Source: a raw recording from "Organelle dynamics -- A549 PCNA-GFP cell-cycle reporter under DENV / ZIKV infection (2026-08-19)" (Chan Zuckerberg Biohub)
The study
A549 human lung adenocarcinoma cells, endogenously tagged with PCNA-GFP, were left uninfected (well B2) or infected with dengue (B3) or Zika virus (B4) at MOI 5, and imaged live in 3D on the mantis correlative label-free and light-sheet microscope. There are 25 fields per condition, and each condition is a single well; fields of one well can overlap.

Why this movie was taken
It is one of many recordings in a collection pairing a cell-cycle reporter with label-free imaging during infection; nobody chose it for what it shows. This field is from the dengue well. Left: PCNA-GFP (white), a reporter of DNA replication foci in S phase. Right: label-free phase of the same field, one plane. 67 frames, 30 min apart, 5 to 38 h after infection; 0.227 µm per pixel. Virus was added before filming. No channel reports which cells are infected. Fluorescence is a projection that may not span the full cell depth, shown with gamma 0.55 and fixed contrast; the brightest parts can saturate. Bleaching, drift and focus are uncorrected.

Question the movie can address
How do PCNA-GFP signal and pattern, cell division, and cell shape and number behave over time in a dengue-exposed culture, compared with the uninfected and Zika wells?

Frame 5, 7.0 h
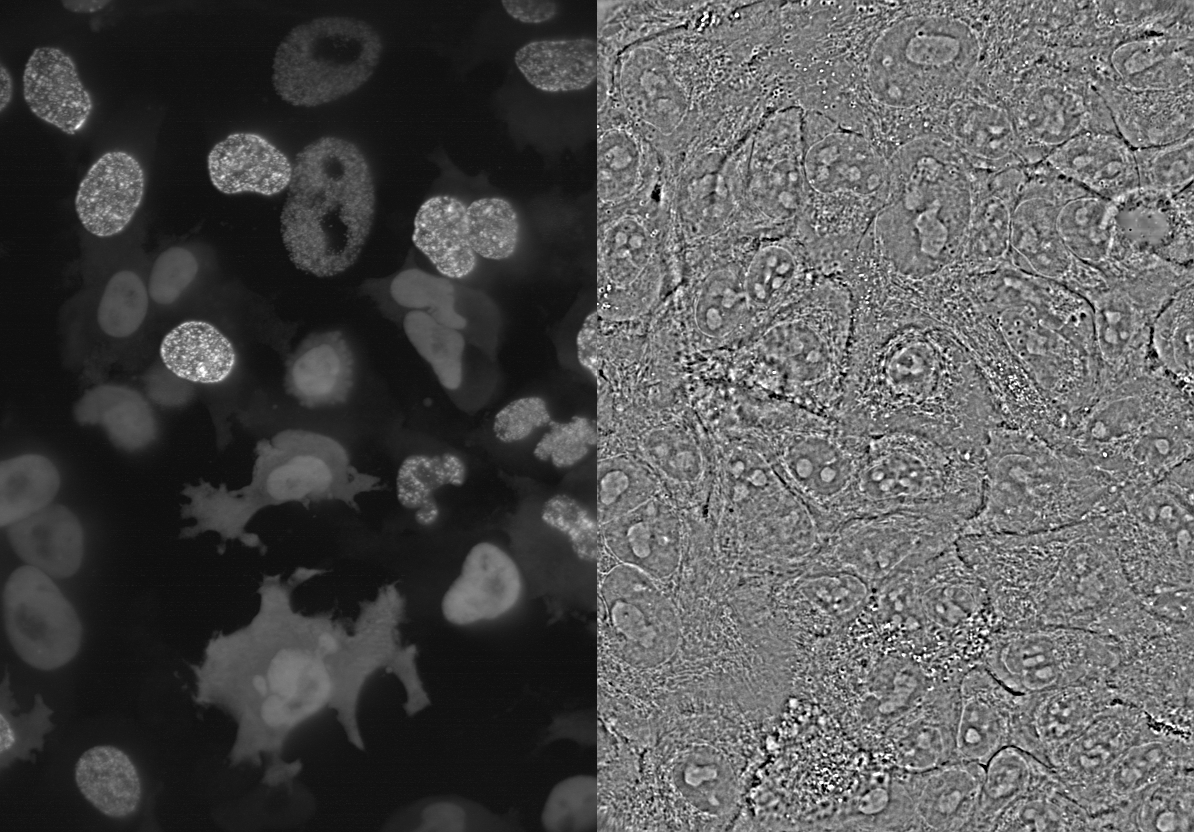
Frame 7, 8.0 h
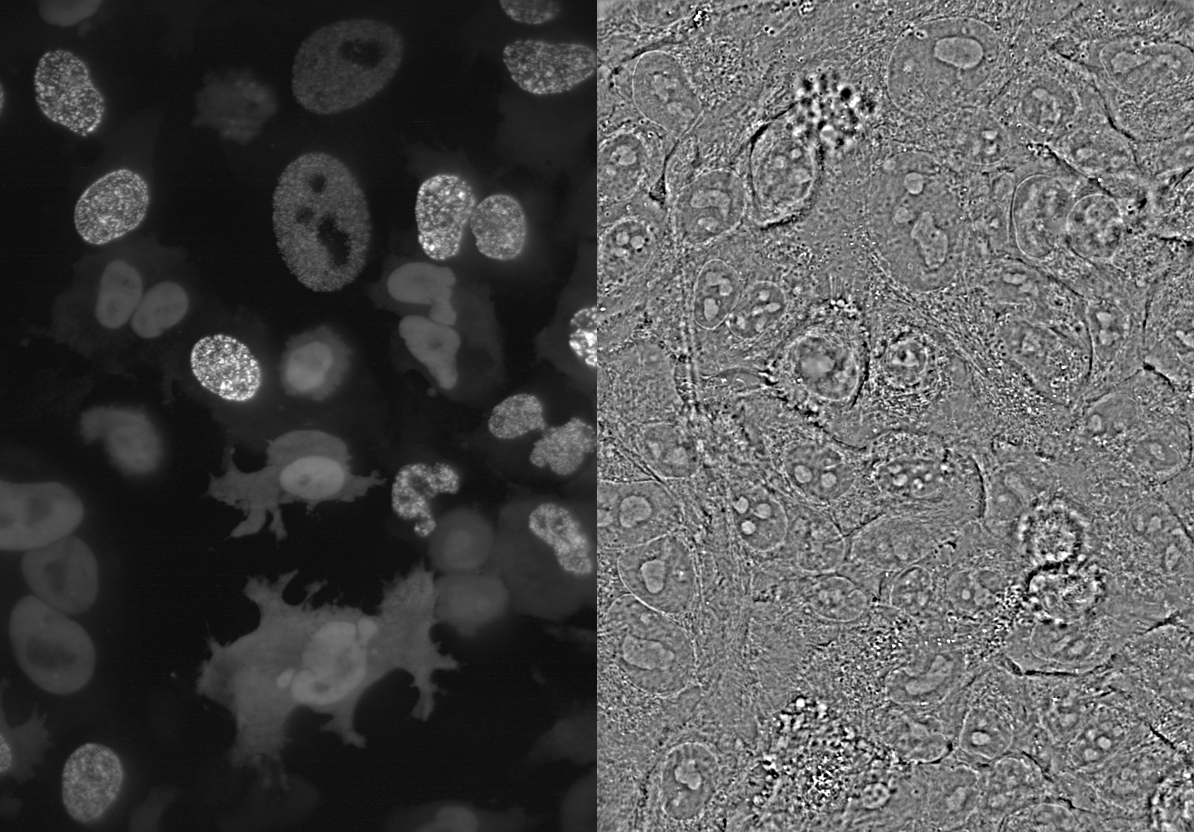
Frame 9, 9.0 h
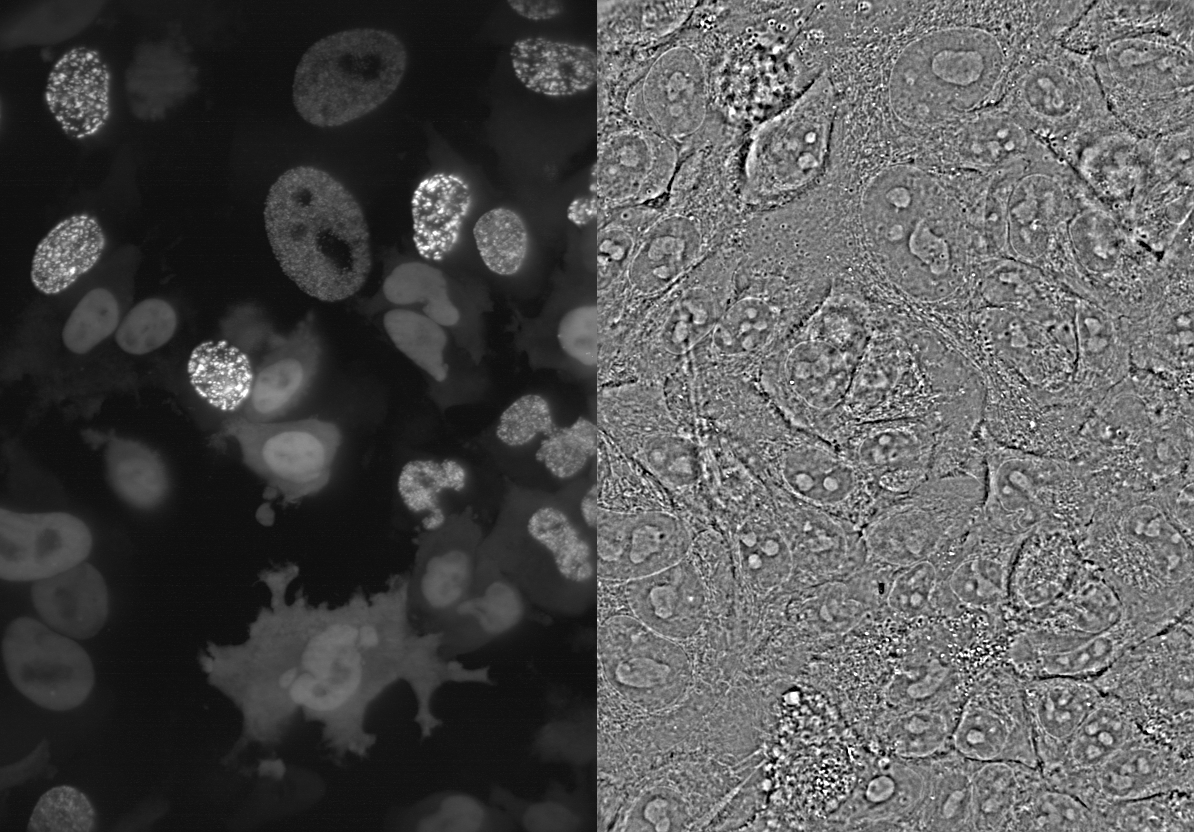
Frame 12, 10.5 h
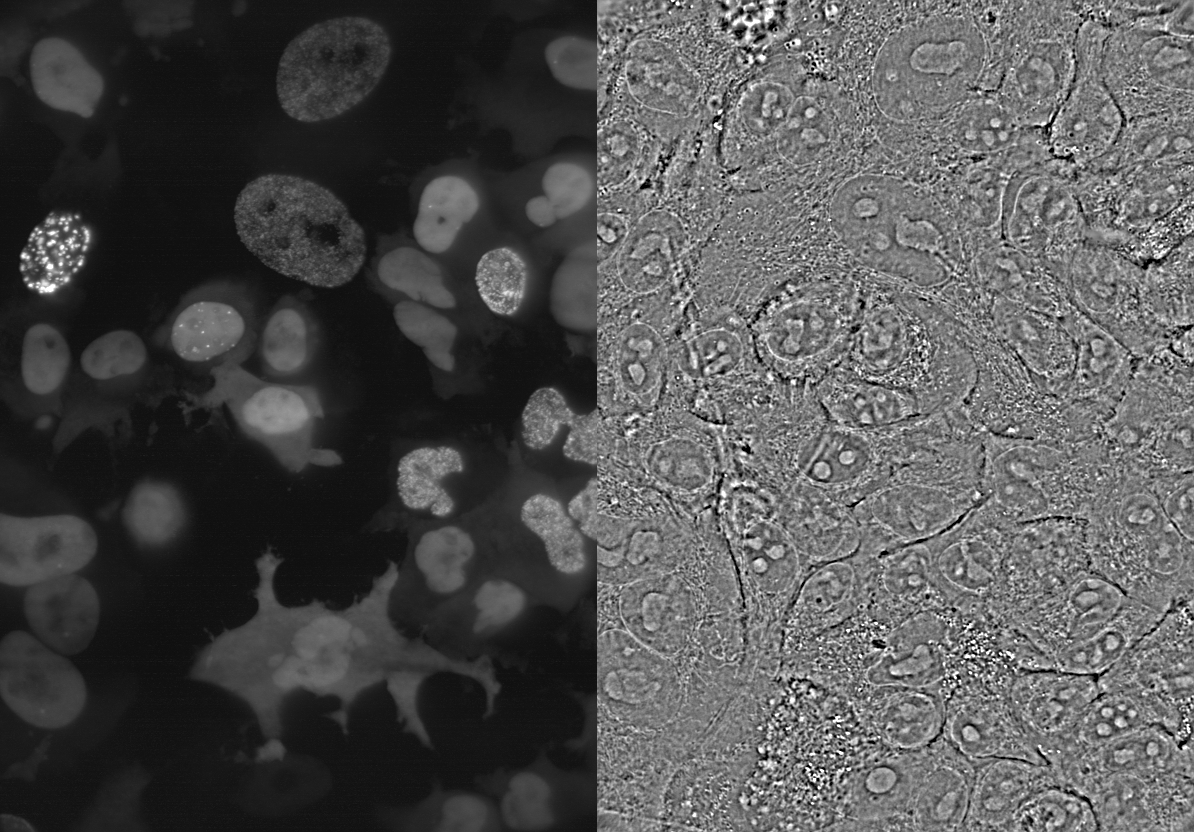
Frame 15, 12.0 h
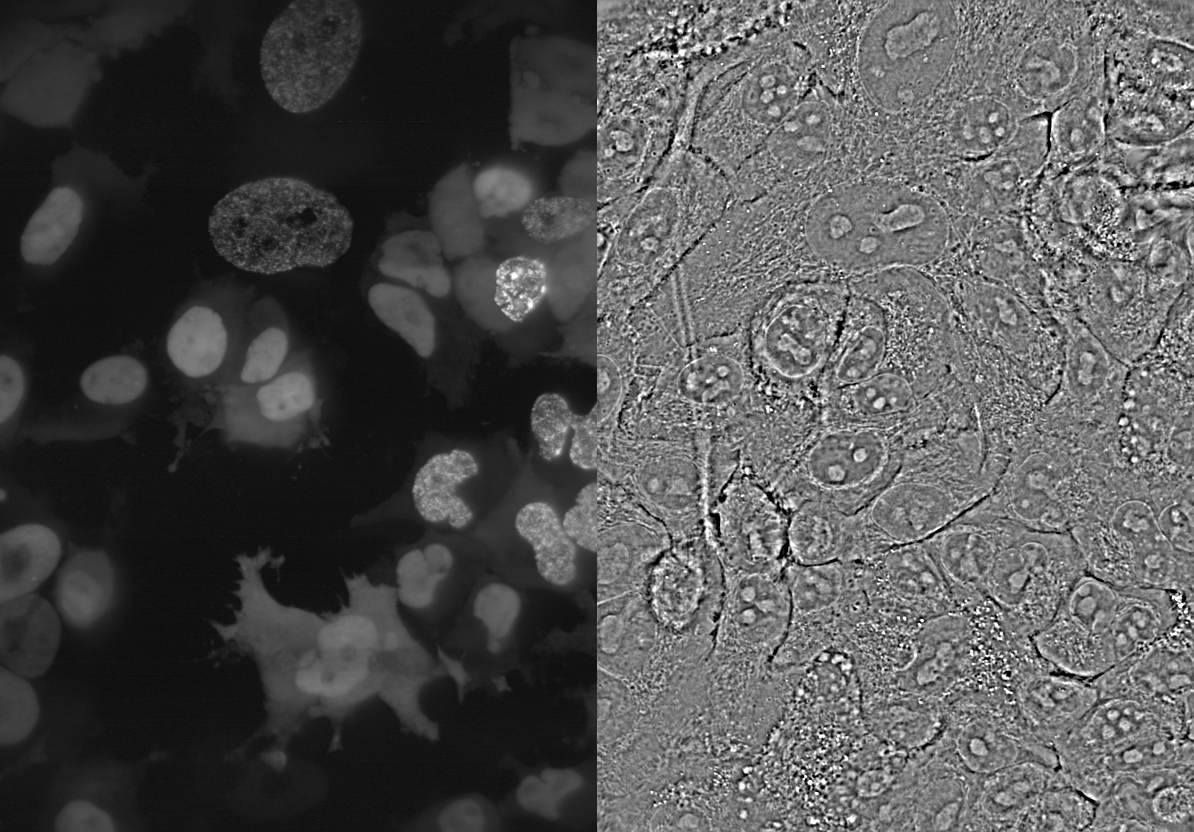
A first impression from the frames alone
Two nuclei followed from smooth to smooth both spend about 16 h in S phase, with opposite outcomes. Seen: the lobed nucleus gains foci at 6.0 h, unloads most by 22.5-23.0 h and condenses at 24.5 h. The crumpled nucleus appears to be the same one later called the large oval nucleus: foci from about 19.5-20.0 h, coarse at 33.5-35 h, gone at 36.0 h, and intact at 38.0 h. The notes did not join these two histories. Established: S phase in cycling human lines commonly takes well under this time. Inference: a slow S class exists here, and slowness alone did not decide fate. PCNA tagging, imaging light, stress or infection could slow replication.

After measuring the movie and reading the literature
Sixteen-hour DNA copying is ordinary in these cultures
Two nuclei in a dengue-exposed culture kept DNA-replication spots for about 16 to 18 hours, but all 8 uninfected nuclei timed from start to finish took 14 to 25.5 hours, so the slow copying does not single these two out or point to dengue.

Tests that could not be run come first: there is no EdU or fibre assay, untagged line, low-light control or infection marker, so the cause of slow replication is untested. The Zika field gave no complete event.

In S phase PCNA gathers into foci, fine at first and coarse late, and is then released. The first reader joined two histories and proposed about 16 h in S for each nucleus, with opposite ends.

The joining is right. The nucleus that crumples at 20.0 h fills with foci at frame 31, keeps them while rounding into the large oval nucleus, and is smooth at frame 63. No weak link occurs in this interval. Its S phase is 16.0 h. The lobed nucleus gains foci at 6.0-6.5 h and unloads most at 22.5 h, but small foci remain to 24.0 h; at 24.5 h only a compact body and fragments are left, most likely death. The oval nucleus is followed for just 2.0 h after unloading, the same age at which the lobed one had broken up. Its fate is unknown, so opposite outcomes are not shown.

The uninfected well decides the rest. Eight of 8 nuclei followed from entry to exit took 14-25.5 h; 2 more died after about 14.5-15 h in S, and 5 were still in S when filming ended, one after at least 30 h. None of the 15 was seen to leave S before 14 h. Dengue field 0128 gave 3 complete phases of 16, about 17 and 22 h. The two nuclei are therefore typical for these two uninfected fields. Slow S followed by death also occurs without virus.

Against a uniform picture, 3 dengue nuclei in field 0128 lost foci after only 7-10 h with no coarse stage, and a few unresolved or border-cut dengue tracks were 14 h or shorter. A small dengue effect cannot be excluded with one well each.

Could processing create this? A projection can hide foci outside its depth, and the contrast and gamma can hide faint ones, shifting end points by a frame or two or mimicking an early fade. It would not create orderly early-to-late patterns over 16 h. All frames were used at 30 min, and both wells share these settings; timing error is about 0.5-1 h.

Published PCNA imaging gives about 7 h in HeLa and 7.6-10.1 h in RPE, U2OS and H9 (nearest paper). What is left as new is only a long S phase in this A549 reporter culture. Clone, tag, light, crowding and intrinsic kinetics remain untested causes. No source paper exists.

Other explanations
(1) Dengue lengthens S: against, 8 of 8 complete uninfected phases are 14 h or more, dengue 4 complete at 16, 16, about 17 and 22 h; a modest shift cannot be excluded at 4 versus 8 and one well each. About 5%. (2) A separate slow class beside fast cells: against, 0 of 15 uninfected nuclei seen leaving S before 14 h; partly for, 1 at 25.5 h and 1 at 30 h or more form a tail, and 3 dengue nuclei kept foci only about 7-10 h, but those skipped the late pattern and are not normal fast S phases. About 12%. (3) Light or tag slows replication: fits both wells, untested; roughly 45% as root cause. (4) Intrinsic A549 or crowding effect: fits, untested; roughly 40%. (5) Identity swap: against; under 3%. (6) Lobed nucleus entered mitosis instead of dying: compact body and fragments at frames 40-41 favour death, overlying debris in phase leaves 10-15% doubt.

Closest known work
Nearest: PMC6423720 (opened, passages): PCNA-mCherry, mean S 7.6-10.1 h in RPE, U2OS and H9, narrowest of the phase distributions; aphidicolin lengthens S. Same readout, other lines; ours is about 1.5-2 times longer with a long tail. PMC3447815 (opened, passages): HeLa PCNA chromobody, S about 7.2 h, 16-20 h in low-dose hydroxyurea, but those cells stayed early-like while ours pass through early, mid and late patterns. PMC11311332 (opened, passages): HeLa Kyoto, S about 7 h. PMC5464964 (opened, passages): endogenous tagged PCNA as reporter; no A549 duration in passages read. PMC6436092 (abstract only): spontaneous replication stress changes synthesis rate. Left as new: only the number for this A549 line under this imaging; no A549 PCNA S duration and no dengue S timing turned up in searches 20-22, 27-29, 32.

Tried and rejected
Tracker and texture threshold served to find candidates; they broke or swapped in crowds and inflated lobed nuclei, so times were read from image strips. The S-entry census returned 38 hits; debris, border-cut nuclei, false onsets and duplicate tracks of one nucleus were discarded by eye. Not counted as complete: field 0008 track 17 (swap); field 0128 tracks 71, 96 and 173, which cross (about 14-22 h, unresolved); field 0128 track 139, which disappears after about 8 h; main bean nucleus, about 14.5-15 h, cut by the border; main track 133, about 14 h or less, cut by the border; main track 156, foci fade within about 3-4 h of first detection and the track is then lost; main upper oval nucleus, at least 13.5 h, entry not seen. The shorter of these go against a uniform 16 h in the dengue well. No significance test: numbers too small, one well per condition.

